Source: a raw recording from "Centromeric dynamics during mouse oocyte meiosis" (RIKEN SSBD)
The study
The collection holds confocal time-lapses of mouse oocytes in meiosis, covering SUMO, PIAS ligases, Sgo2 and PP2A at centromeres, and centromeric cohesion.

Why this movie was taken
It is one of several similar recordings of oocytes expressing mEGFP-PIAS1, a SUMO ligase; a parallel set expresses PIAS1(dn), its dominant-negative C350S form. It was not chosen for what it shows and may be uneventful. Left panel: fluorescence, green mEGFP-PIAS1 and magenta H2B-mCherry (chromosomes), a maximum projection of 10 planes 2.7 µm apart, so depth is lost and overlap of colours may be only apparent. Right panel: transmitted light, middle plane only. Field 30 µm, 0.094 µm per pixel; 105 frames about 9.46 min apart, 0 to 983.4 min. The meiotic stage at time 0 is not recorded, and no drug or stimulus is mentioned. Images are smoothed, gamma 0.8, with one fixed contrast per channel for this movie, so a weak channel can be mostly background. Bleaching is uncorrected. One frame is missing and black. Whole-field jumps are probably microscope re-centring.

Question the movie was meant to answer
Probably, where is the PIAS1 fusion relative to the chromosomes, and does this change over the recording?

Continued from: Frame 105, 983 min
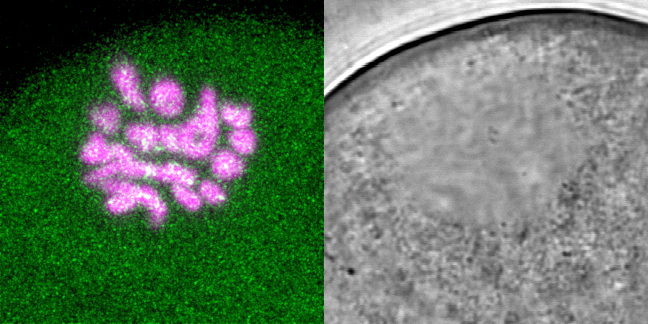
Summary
A mouse oocyte resumes meiosis when CDK1 escapes inhibition. It dismantles its germinal vesicle, condenses paired homologues into bivalents and attaches them to a spindle. Separase should then cut arm cohesin, while Sgo2–PP2A protects centromeric cohesin.

Here the oocyte began in prophase I and kept its nucleus through 76 min. Chromatin drew into lobes by 66 min, the nuclear outline buckled by 85 min, and by 104 min nucleolus and outline were gone. Bivalents were distinct by 132–151 min, then spread over about 25 µm by 170 min. They kept changing neighbours until parallel, probably tension-stretched rods appeared at 246–274 min. A rough band formed by 321–359 min, and fibres and rods turned together by 435 min. The band shortened to about 16 µm by 681 min, but outlying bivalents repeatedly left and rejoined it. Between 813 and 842 min the band probably tilted end-on, resolving rounded bodies and a ring-shaped bivalent in a disc about 16 µm across by the end. Some alignment may also have been lost. Homologues had not visibly separated by 983 min.

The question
The movie largely answers where PIAS1 is. mEGFP-PIAS1 was nuclear and followed chromatin from the start, increasingly so until 76 min. It left chromatin and fell to background between 76 and 85 min, as the envelope gave way. The signal then climbed slowly across the cell, and an excess over the chromosomes became measurable by 312–359 min and clear by 558 min. Late in the movie chromosomes were about 1.6–1.7 times as bright as the spindle area around them. H2B-mCherry was already bright when this excess was small, and two sister oocytes expressing the C350S form showed no such excess, so bleed-through is unlikely. The enrichment coats whole bivalents. From 823 min it includes brighter specks, still present at 983 min. Whether these are centromeric remains unanswered: there is no centromere marker, the specks lack consistent pairing, and projection can create false overlap.

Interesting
1. The oocyte remained in meiosis I about 15 h after breakdown began, with repeated loss of alignment. Two sister PIAS1 oocytes divided after about 7.5 and 9.5 h, a third had not by the end, and two C350S oocytes divided after 7–8 h. A few misaligned bivalents rarely hold the mouse meiosis I checkpoint (PMC3898714), so wider attachment defects or failed cohesin cleavage may be needed; excess PIAS1 or imaging stress could contribute. I am confident of the delay, not its cause. Compare uninjected, mEGFP-only and C350S oocytes, image securin and cyclin B1, and inhibit Mps1.

2. mEGFP-PIAS1 left chromatin within one 9 min interval, while the nuclear outline was buckling but not gone. Leakage alone should spare a bound pool, so active release, perhaps by CDK1, or degradation probably contributed. Timing confidence is good to one frame. Image every minute with an inert nuclear reporter and a lamin marker, with and without proteasome inhibition.

3. mEGFP-PIAS1 returned to chromosomes over hours during a prolonged prometaphase. Continued expression may simply fill weak binding sites, or SUMO targets may accumulate there. Confidence in chromosome enrichment is high, in centromeric binding low. Two sister oocytes formed bright discrete foci during or after anaphase I, so the fusion can concentrate locally. Test with single-plane imaging and a centromere marker, C350S matched for expression, and endogenous PIAS1 and SUMO staining.

